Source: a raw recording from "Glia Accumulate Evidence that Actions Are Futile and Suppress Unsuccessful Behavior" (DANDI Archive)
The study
Paralysed larval zebrafish swim fictively in virtual reality. Tail electrodes record swim commands while a forward-drifting grating prompts swimming. In open loop, swims no longer move the grating. The authors ask how the brain detects failing actions and switches between active and passive behaviour.

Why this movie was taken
It is one of many light-sheet recordings made to compare neurons and radial astrocytes (glia) with behaviour; nobody chose it for what it shows. Larva 20170203-1, 8 days old, two-colour calcium indicators (brighter = more calcium). Top: neurons; bottom: radial astrocytes, inferred from labelling because the file names the channels the other way round. Left: fluorescence; right: dF/F against each pixel's 20th percentile in this clip, black 0 to white +25%, smoothed. Seen from above, forebrain left, hindbrain right; may be rotated or mirrored. Mean of 3 of 28 planes, pixels binned 6x6, so single cells may not be resolved; no motion or bleaching correction. 150 frames over 58.57 s, about 0.39 s apart; scale not recorded. Open loop throughout; grating drifts forward, at 2x speed 33.6-34.0 s. Swim bouts: one at 0.6 s, ten at 17.9-26.2 s, one at 47.0 s. The excerpt was placed around a randomly chosen swimming stop.

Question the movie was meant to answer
Does calcium in neurons or radial astrocytes change around swim bouts and pauses without visual feedback, and if so where and when?

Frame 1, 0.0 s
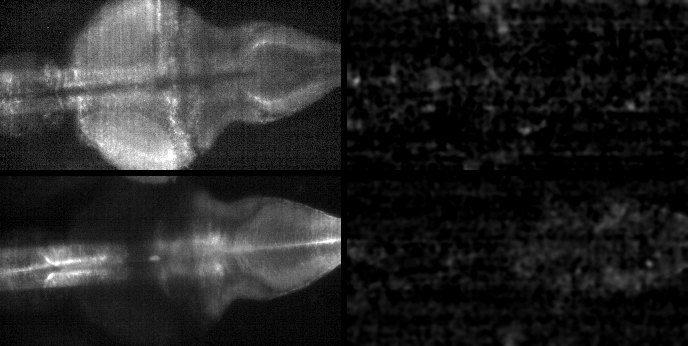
The larval brain holds two interacting cell populations here. Neurons fill the paired optic tecta, the large lobes that process vision, and continue through the hindbrain, where the circuits that turn visual drift into swim commands lie. Radial astrocytes show a different layout: their label is strongest along the midline, where such cells typically have their bodies beside the ventricle, and fans out through the hindbrain as the fine processes they send toward the brain surface among neurons and synapses.

Normally, forward drift drives the optomotor response: the fish swims, sees the scene slow, and adjusts its vigour. Open loop breaks that link, so each swim fails. The test is whether either population tracks these failed attempts and the pauses. Neuronal calcium usually follows spiking within a second or so; astrocyte calcium, released from internal stores or entering through channels, often builds over seconds, for example after noradrenaline, and so could integrate failures.

At this moment, before the bout at 0.6 s, both populations sit near their low reference. Neuronal dF/F is scattered speckle, mostly noise, with a few faint patches. Hindbrain astrocytes are slightly but diffusely raised, perhaps a remnant of earlier activity or slow baseline drift; one frame cannot separate these.

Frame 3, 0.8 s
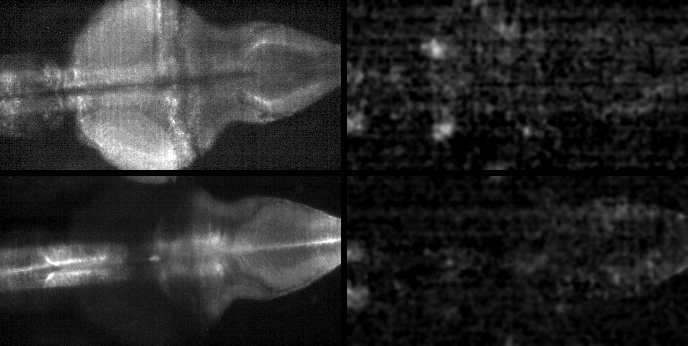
Neurons in the front part of both optic tecta raised their calcium together around the swim bout. Two compact patches, one on each side of the midline, are absent at 0.4 s and clear at 0.8 s, spanning the bout at 0.6 s. A rise within one sampling step fits a burst of spiking, and the near mirror symmetry suggests a shared bilateral input rather than noise. The grating did not change speed, but its bars still sweep past both eyes, so the source could be visual. It could also be a swim-related signal such as a copy of the motor command, or a spontaneous burst in tectal or underlying pretectal cells. One bout cannot decide between these. Hindbrain neurons show at most a faint, brief, diffuse increase.

Hindbrain astrocytes keep their weak, patchy elevation with no clear rise, so this single failed swim has evoked no visible glial response so far. The small spot at the forebrain's edge appears in both channels; slight movement and joint activation both remain open.

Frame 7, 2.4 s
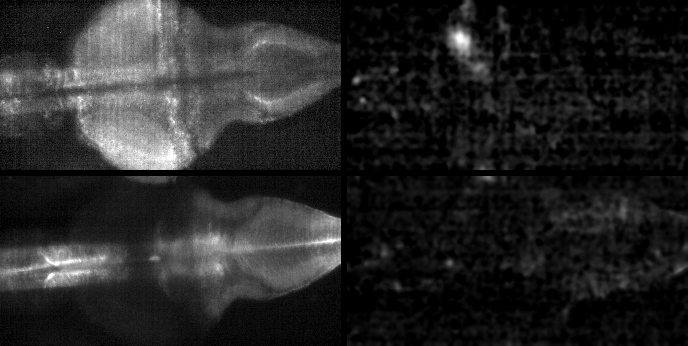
Activity has moved from a brief bilateral event to a local one in a single tectum. The paired front-tectal patches fade quickly, one almost gone by 1.2 s and the other by about 2 s, so their cells fired briefly rather than kept firing through the pause. In one tectum, calcium rises near the lateral edge from 1.2 s, then more strongly deeper inside, behind the earlier patch, peaking so far at 2.4 s with a weaker tail toward the midline.

No swim occurred and the grating speed was constant, so this second event needs neither a motor command nor a speed change. It may be a spontaneously active group of neighbouring tectal neurons, as known from other larvae even without eyes (PMC6021757), although the passing bars could also drive it. Because it arises in a different place and on one side only, it does not say what caused the first pair.

Hindbrain astrocytes keep their weak elevation on both flanks without building up, so no delayed glial response to the single bout is visible nearly 2 s later.

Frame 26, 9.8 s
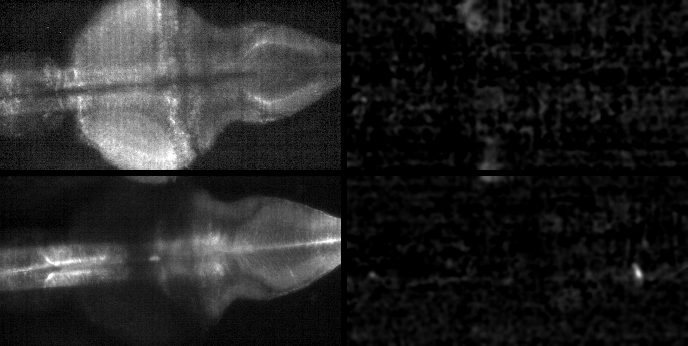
Neurons in the front of both tecta keep firing as a pair during a pause without any swim, and on a regular schedule. After the first pair at 0.8 s, both fronts light up again at 4.7 s and at 8.6 s, each time in nearly the same places, with one side stronger. Intervals near 3.9 s suggest a regular drive. The steadily drifting grating supplies one, since each bar passing the same part of the visual field would excite the same cells. A swim command cannot be needed, because no bout accompanies the later pairs. A different group in one tectum spreads deeper by 3.5 s and forms an arc by 4.7 s; it outlasts the brief pairs, so it may be ongoing local activity. The tecta are nearly quiet at 7.5 s, and by 9.8 s only patches near the lateral edges remain.

Astrocytes lose most of their diffuse flank elevation by 4.7 s and decline slowly afterwards, arguing against a build-up after the failed bout. Compact hindbrain events appear instead: one near the midline from 6.3 to about 8.3 s, then another farther back on the opposite flank from 7.9 s, slightly elongated. These are probably local calcium transients in single astrocytes or their processes, without matching neuronal signal.

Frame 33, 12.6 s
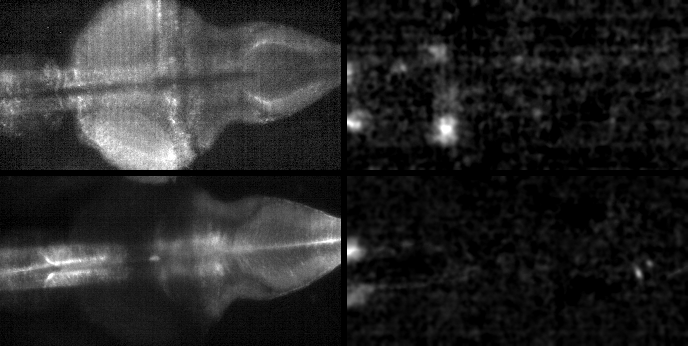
The front tectal pair fires again, well before the next swim and about 3.9 s after the last pair. Activity near the lateral edges dies down, apart from a weak, diffuse flicker at 11.0 s and a small outer-edge patch at 11.4 s, and the tecta are nearly quiet at 11.8 s. By 12.2 s a compact patch of neurons in the front half of one tectum is bright; by 12.6 s it has a weaker extension toward the midline and a smaller partner in the opposite tectum. Such a fast onset fits synchronous spiking. A fourth pair at the same interval, without a bout, makes a visual response to the passing grating bars the likeliest cause; a regular internal rhythm is the main alternative.

The forebrain's front edges brighten on both sides in both channels. The glial signal is already faintly visible on one side at 11.8 s, and the stronger side differs between channels, so simple crosstalk fits poorly, although movement remains possible.

The rear hindbrain astrocyte event has lasted nearly 5 s, dimming slowly, and a tiny second spot joins it by 12.6 s. Such persistence suits a slow local glial transient, with no wider recruitment.

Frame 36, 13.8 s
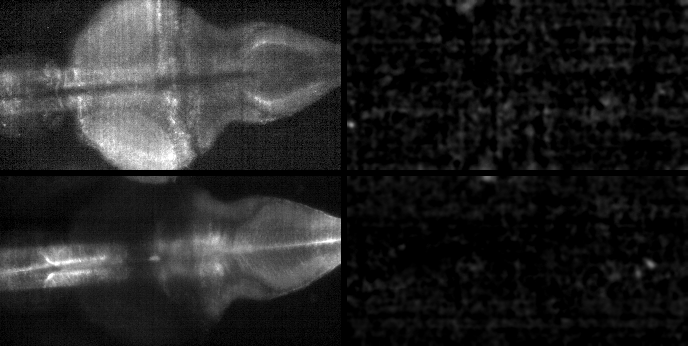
The front tectal pair fired only a short burst, and the tecta fall quiet about 4 s before the next swim. The bright front-tectal patch collapses to a diffuse haze by 13.0 s and is gone by 13.4 s, so firing probably stopped almost at once. Its fainter partner in the opposite tectum lingers slightly longer, fading by 13.8 s, so the two groups may be recruited together without sharing one time course. Weak signals then appear at the tecta's outer edges. If passing bars drive the front groups, such a hand-over to another part of the tectal map is expected as a bar moves on. The small signal at the near edge of the glial panel is the tectum's own neuronal image running across the panel boundary, not astrocyte activity.

In the rear hindbrain, the first astrocyte spot dims after about 5 s while its tiny neighbour, slightly farther back and nearer the midline, brightens and outlasts it. This could be calcium passing between processes of one cell or adjacent cells, or two independent transients. It stays confined, and hindbrain neurons show no matching event.

The forebrain-edge signals fade over the same interval; their cause remains open.

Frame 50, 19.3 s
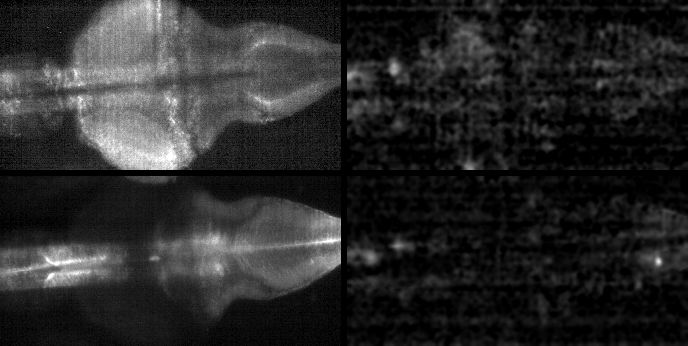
The system moves from pause to a swimming episode, and both hindbrain neurons and astrocytes begin to rise with it. Before the first bout at 17.9 s, the tecta keep their schedule: a front patch at 14.5 s, about half a cycle after the last pair, then a bilateral pair at 16.5 s, a full cycle on. The strong front patch at 18.5 s falls near the next half cycle, so it needs no link to swimming. Half-cycle responses could come from the light and dark edges of each bar.

At 17.3 s the hindbrain is quiet in both channels; by 18.5 s neurons brighten in a rear patch and along both bright rear borders, then settle into a diffuse rise of about 2.5% by 19.3 s. This fits swim-command activity, though thin changes along borders could be slight movement. One small rear neuronal patch was also active at 14.1-14.9 s, without a swim.

The earlier rear astrocyte spot had faded by 16.5 s. A brighter one, slightly farther back, appears at 18.1 s. Around it both rear flanks rise by about 2.5% within 0.6 s of the first bout, waver, and stand there again at 19.3 s. The glial change is far larger than the neuronal signal could bleed into that channel.

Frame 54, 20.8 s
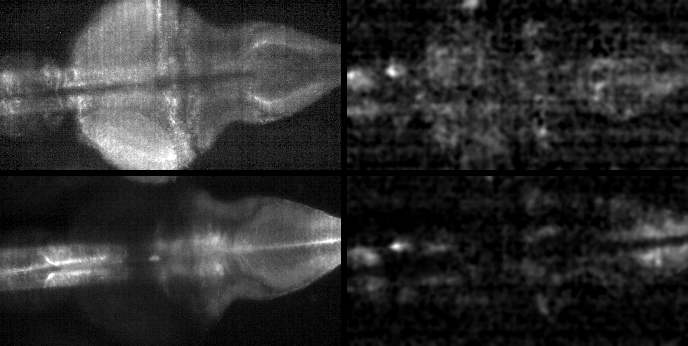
Hindbrain radial astrocytes strengthen a shared, two-sided calcium rise that began within a second of the first bout. Rear-flank calcium climbs unevenly from about 3% at 19.3 s to 6% at 20.8 s, absorbing the earlier compact spot. The flanks, rich in astrocyte processes, rise while the strongly labelled midline changes less, so calcium probably climbs mainly in processes rather than in cell bodies. A sideways shift could not do this, because it would brighten one flank and dim the other; movement in depth is not excluded. In other larvae, open-loop swimming raises astroglial calcium throughout the hindbrain, and noradrenaline acting through alpha-1 receptors drives it (PMC12265949). This rise fits that response, although neither noradrenaline nor futility is measured here.

Hindbrain neurons also rise diffusely, to about 6-7% at 20.8 s, and extend farther forward than the glial signal, as expected during repeated swim commands.

Spots near the forebrain midline, present since about 18.9 s, persist in both channels, with a larger relative change in the glia. That is too strong for crosstalk and probably reflects joint local activity. The paired front-tectal groups flash at 20.0 s, on their usual schedule, and fade by 20.8 s.

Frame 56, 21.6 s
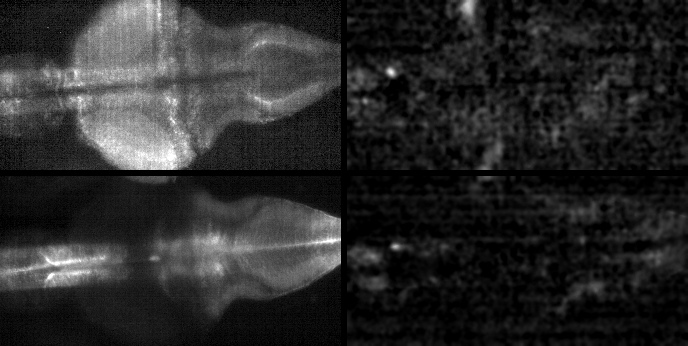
The hindbrain astrocyte rise falls back from its first peak but does not end, while the swimming episode runs on to 26.2 s. Glial calcium in the rear flanks drops from about 6% at 20.8 s to 4% at 21.2 s and 2.4% at 21.6 s, still several times the noise above its level before swimming. Brief peaks on a maintained elevation could reflect separate inputs around individual bouts, but the times of these bouts are not given. A fast component in fine processes on top of a slower one is another possibility. A faint glial signal of about 1% also stands farther forward on the hindbrain flanks, including an oblique streak on one side; it is too weak to call a spreading wave.

Hindbrain neurons fall over the same interval, from about 7% to 2%, and also stay above their level in the pause, as expected if swim-related firing is intermittent. Because the two channels dip together, shared movement in depth could add to both.

Calcium signal rises at the outer edges of both tecta about a second after the front pair, resembling the hand-over seen in the pause.

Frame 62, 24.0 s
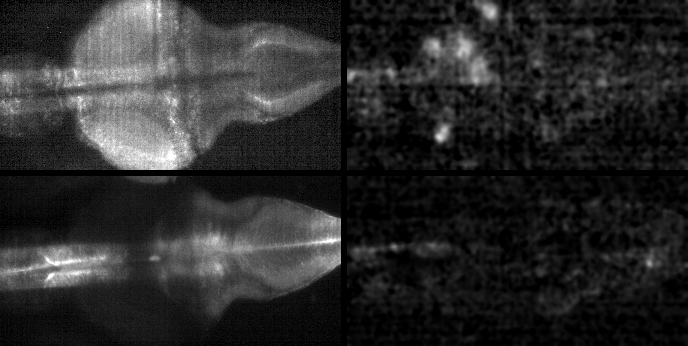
Hindbrain astrocytes hold a modest, fluctuating calcium elevation while swimming continues. In the rear flanks it dips to about 2% at 22.0 s, returns to nearly 4% at 22.8 s and settles near 2% by 24.0 s, never reaching its level in the pause. Farther forward, weak paired flank streaks peak near 22.0 s. The elevation is maintained rather than growing with each bout, so it reports the active episode more plainly than a running count of failures. Within it, two compact sites reappear where they were active in the pause: one near the midline farther forward (21.6-23.2 s), and one beside the rear midline that persists to 24.0 s. These are probably local transients in the same cells or processes.

Tectal neurons fire in a strong, mostly one-sided burst. One tectum rises faintly at 23.2 s, fills a broad front-to-middle patch by 23.6 s and resolves into compact groups by 24.0 s, when a small patch also lights up in the opposite tectum. The two front patches at 24.0 s arrive on the regular schedule and need no swim. The deeper part does not recur every cycle and resembles the early deep burst, so local recurrent activity remains plausible there.

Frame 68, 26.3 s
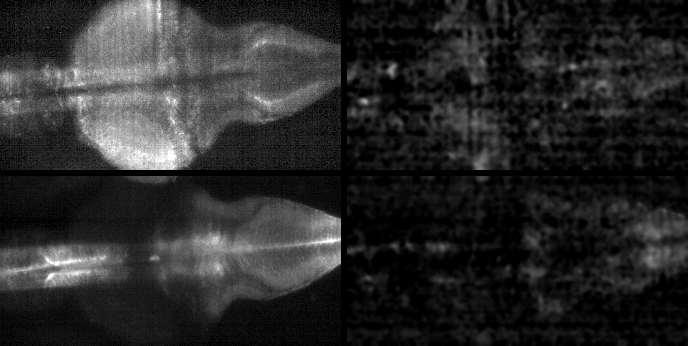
Hindbrain radial astrocytes rise again as swimming reaches its last bout, at 26.2 s. Rear-flank calcium, still elevated at about 2-2.5% at 24.0-24.4 s, reaches nearly 4% at 24.8 s, eases, then climbs to about 4.5% at 26.3 s on both sides of a less responsive midline. Their compact rear spot persists through much of the interval, and paired streaks farther forward on the flanks are clearest at 25.2-25.6 s. Glial calcium has therefore stayed above its pause level throughout the episode, with renewed peaks, as repeated failed swims might produce. Swim effort itself would predict much the same, and nothing here separates effort from failure. Decay over several seconds after swimming would favour a slow glial component over a mere copy of the neuronal signal.

Hindbrain neurons stand 3-4% above their pause level at 26.3 s, consistent with a final swim command. The tectal burst mostly fades by 24.8 s, then both tecta brighten diffusely, with a stronger patch at one outer edge.

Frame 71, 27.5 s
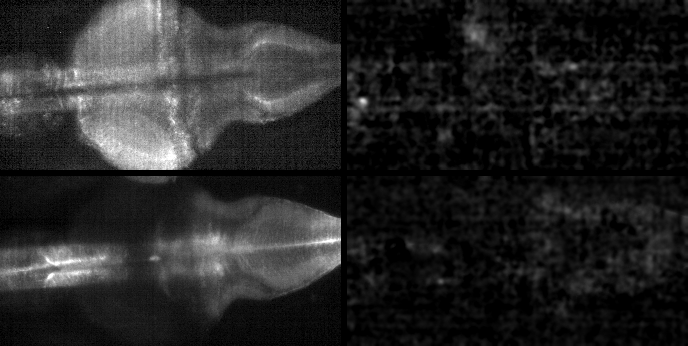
As swimming stops, astrocyte calcium falls but has not returned to its level before the episode. In the rear flanks it drops from about 4.5% at 26.3 s to 3% at 26.7 s and 1.6-1.9% at 27.1-27.5 s, when a weak haze still covers both sides and the forward flanks. The fast part thus ends with the bouts, while a small remainder enters the pause. That leaves room for a slow glial tail, although a second or so is too short to separate it from indicator decay.

Hindbrain neurons brighten to about 4% at 26.7 s, just after the last bout, then fall to about 1% by 27.5 s, fitting brief swim-command firing and indicator decay.

Tectal neurons do not follow this decline: a compact group in the middle of one tectum appears at 27.1 s, off the regular front-tectal schedule, with a weaker partner at the opposite outer edge, and is fading by 27.5 s. It may be local spontaneous firing. A small forebrain spot persists in the neuronal channel without a clear glial counterpart by 27.5 s, making local neuronal activity more plausible there.

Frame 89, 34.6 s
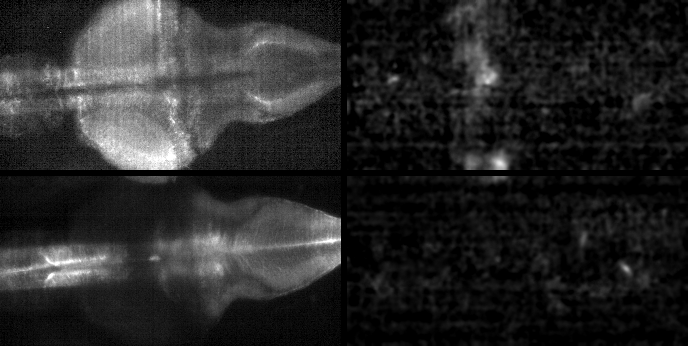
Astrocyte calcium settles slowly as the pause deepens. The rear hindbrain stays about 1% above its trend from 28 to 32 s and slightly less to 34.6 s, and the flanks farther forward stay about 1% up throughout. This small tail outlasts the neuronal rise, which ends near 28 s, and fits the slow return of astroglial calcium after open-loop swimming reported in other larvae (PMC12265949); drift could mimic so small a change. Two confined, elongated transients stand out. One, in the rear hindbrain on one flank, starts at 29.1 s and persists to 34.6 s. The other, farther forward across the midline, starts at 31.4 s where a site was active at 6.3 s, and is fading by 34.6 s. They suggest calcium in individual radial processes.

The front tectal pair fires at 27.9 s on its schedule, then only weakly at 31.8 s. Much stronger firing follows the 2x speed step at 33.6-34.0 s. At 34.2 s one outer edge is bright, and by 34.6 s a band crosses the other tectum to a bright patch near the midline. Onset within 0.6 s of the step, after a quiet 33.4 s, makes a visual response to it likely. No swim accompanies it.

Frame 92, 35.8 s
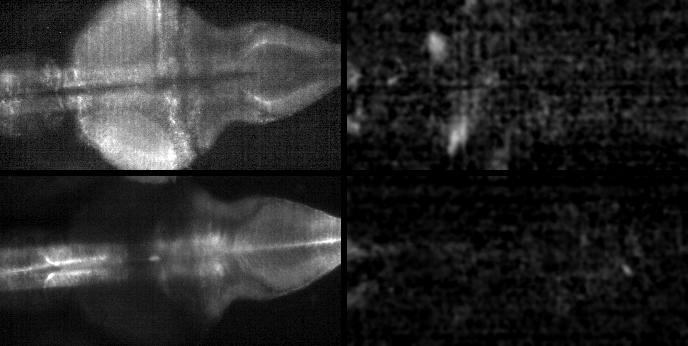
Tectal firing passes from the response that followed the speed step back to the regular front pair. The band across one tectum is gone by 35.0 s, the patch near the midline fades through 35.4 s, and the opposite outer-edge group fades more slowly. Meanwhile, a front-to-middle group in the second tectum starts weakly at 35.0 s and is strong by 35.4 s, when a front group joins in the first tectum; both persist at 35.8 s. Their places and timing match earlier cycles, close to where two further cycles after 27.9 s would put them, so they are probably driven by the next passing bar rather than by the step itself. Their staggered onsets may reflect the bar reaching slightly different parts of the two tectal maps. No swim follows.

Radial astrocytes stay uncoupled from this: the rear hindbrain transient continues, and its forward partner is almost lost. Forebrain edge spots at 35.8 s have faint glial-channel counterparts, so movement or joint activity remains possible.

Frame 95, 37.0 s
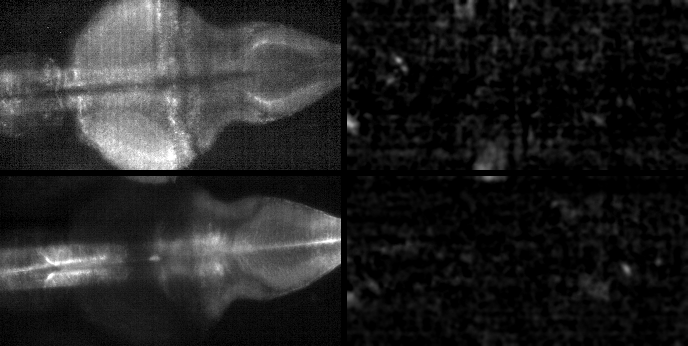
Tectal firing moves from the fronts to the outer edges about 3 s after the speed step ended, still without a swim. The two groups active at 35.8 s collapse within one sample, leaving a faint residue in the second tectum. At that tectum's outer edge, a weak signal spreads at 36.2 s, becomes compact and bright at 36.6 s, then broadens inward by 37.0 s, when a weaker patch is clear at the opposite outer edge. Compared with its place at 35.0 s, the edge signal lies slightly nearer the head. The tectum maps visual space, with its front part serving the view ahead (PMC7550190), so a forward shift along it is what a tail-to-head moving bar should produce. The earlier front-to-edge sequences could belong to the same sweep, without needing spontaneous assemblies or border movement. Near the front of the first tectum, tiny flickering points may be a few active cells.

The rear hindbrain astrocyte transient holds, even brightening slightly. Lasting about 8 s so far, it fits slow, local process calcium. Faint haze appears beside it at 37.0 s; hindbrain neurons stay quiet.

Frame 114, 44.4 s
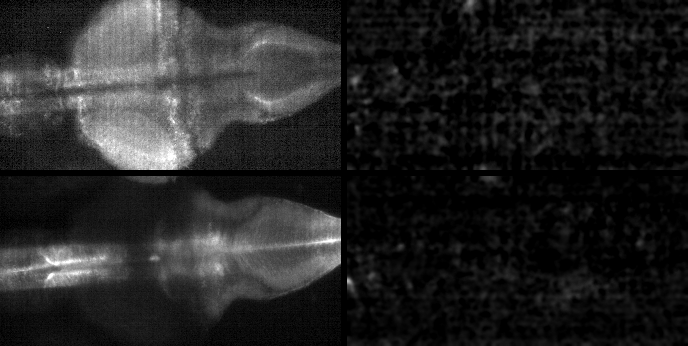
The same front tectal groups fire in pairs 3.9 s apart, still without a swim. After the outer-edge signal fades, a front patch appears in each tectum at 38.9-39.3 s, with a smaller one nearer the midline. The patches are gone by 40.9 s, a weak pair appears near the half cycle at 41.7 s, and both return strongly at 42.8-43.2 s in nearly the same places. By 44.4 s they are silent. The stronger side switches between the two strong pairs, so the tecta share the timing but not the strength of their response. Steady drift at a fixed cycle explains the recurrence better than spontaneous firing; local excitability may set the size.

The long rear hindbrain astrocyte transient fades by about 40 s, with haze beside it until then, so limited spread is possible. A rear-forebrain site active during swimming flares again in glia at 38.1 s and fades over about 3 s, overlapping weaker neuronal points, so joint local activity fits better than crosstalk. At the forebrain's front edge, a separate astrocyte signal rises from 42.5 s to a peak near 44.0 s, with no neuronal counterpart. Faint paired hindbrain flank streaks at 43.2 s vanish by 44.4 s.

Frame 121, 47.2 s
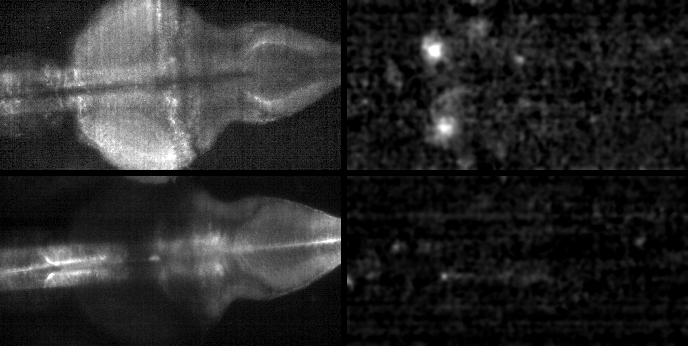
Paired front-tectal groups fire around the lone bout at 47.0 s, but they are on their usual schedule. A faint signal in both tecta at 45.2 s becomes a strong, mostly one-sided burst at 45.6 s, near the half cycle, and is nearly gone by 46.4 s. Both groups are then bright at 46.8 s, stronger in the other tectum, and persist at 47.2 s with a faint arc toward the midline. That is one full cycle after 43.2 s, so the burst would be expected with or without a bout. A rise already visible before the bout cannot be feedback from its failure. In other larvae, tectal assemblies do precede hunting and some tail movements (PMC4386024, PMC6021757). Here the bout at 0.6 s fell at nearly the same point in the cycle, so a passing bar might help trigger swims, but two bouts cannot show it.

Hindbrain neurons brighten only weakly at 47.2 s, close to noise. Radial astrocytes show no widespread hindbrain response. Local signals were already under way before the bout: the front forebrain edge stays bright, a compact site beside the rear hindbrain midline has been faintly active since about 45.6 s, and the rear-forebrain spot returned from about 46 s.

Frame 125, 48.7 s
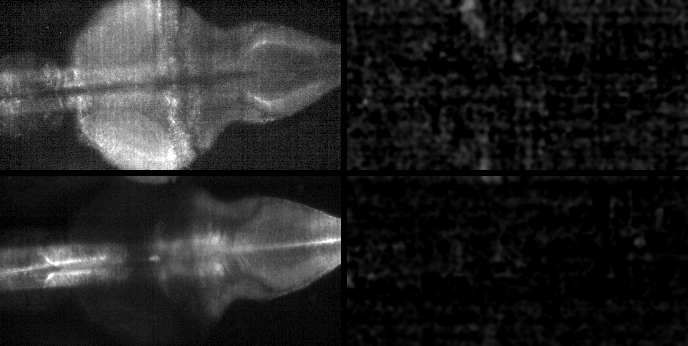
Tectal firing around the lone bout ends quickly, and activity passes toward the outer edges. Both front assemblies collapse to haze by 47.6 s, the signal in one tectum briefly hollow with a brighter rim. A broader patch behind the other assembly then gives way to an elongated group toward that tectum's outer edge, which fades from 48.0 to 48.7 s; a weaker signal appears at the opposite edge. This front-to-edge sequence, with a lag of about a second, repeats what happened in pause cycles. It fits the grating's sweep across the tectal map and needs no swim-failure signal.

A small neuronal spot near one tectum's rear margin, faint at 47.2 s, peaks at 47.6 s and fades over about a second. This timing suits swim-related firing in a few cells, but one event cannot establish that.

Hindbrain astrocytes show only faint paired flank signals at 48.0 s, gone by 48.3 s, and the rear-forebrain spot vanishes too, while the front forebrain-edge signal dims slowly and the compact rear midline site continues faintly. By 1.7 s after the bout, rear-flank calcium matches its earlier trend, so no widespread glial response is visible, as after the first lone bout.

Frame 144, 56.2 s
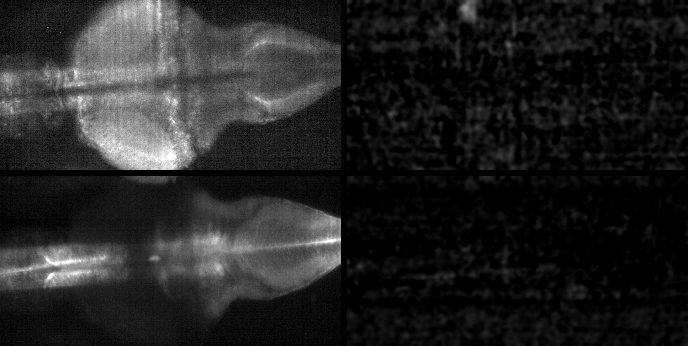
The front-tectal neurons again fire as a pair, twice 3.9 s apart and without a swim. Both patches are bright at 51.1 s with haze between them, gone by 52.7 s, weakly present near the half cycle at 53.1 s, and bright again in nearly the same places at 55.0 s. Outer-edge signals recur between and after them. The pairs keep the schedule of earlier cycles through swimming and pause alike, so they are probably driven by the grating bars, and the burst near the lone bout needs no swim-related cause.

The small neuronal spot near one tectum's rear margin also returns at 51.1 s, weakening my earlier swim-related reading. Near the bright hindbrain borders, single neuronal spots appear on one flank at 49.9 s and the other at 51.1 s. The first overlaps a glial spot, so joint activity is possible.

The compact astrocyte transient beside the rear hindbrain midline, which began before the bout at about 45.6 s, is clearest at 49-52 s and fades by about 53-54 s. It stays local: 9 s after the bout, no widespread glial response has developed.

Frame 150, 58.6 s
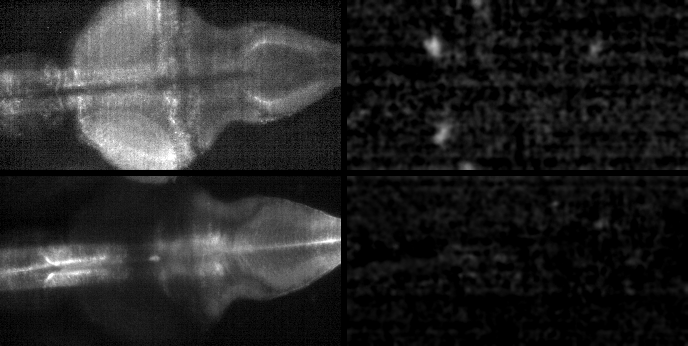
Front-tectal neurons fire on the same cycle to the end of this pause. As the previous outer-edge signal fades, diffuse groups rise in both tecta at 56.6 s, strengthen by 57.0 s and collapse by 57.4 s, while cells at one outer edge peak and then dim. At 58.6 s a more compact pair appears slightly farther forward. The diffuse event falls half a cycle after 55.0 s and the compact pair near the full cycle, so the 2 s spacing is the half-cycle response rather than a loss of rhythm. The light and dark edges of one bar could produce the two, and passing bars remain the likeliest drive.

Near one bright hindbrain border, a neuronal spot at 58.6 s overlaps a fainter glial spot, so joint activity and movement stay open.

Hindbrain astrocytes show only small local spots over 11 s after the last bout, with no wider rise. Both lone bouts therefore passed without a visible shared glial response, whereas the ten-bout episode carried one. That fits a need for repeated swims, but with a single episode and three averaged planes it remains a suggestion.

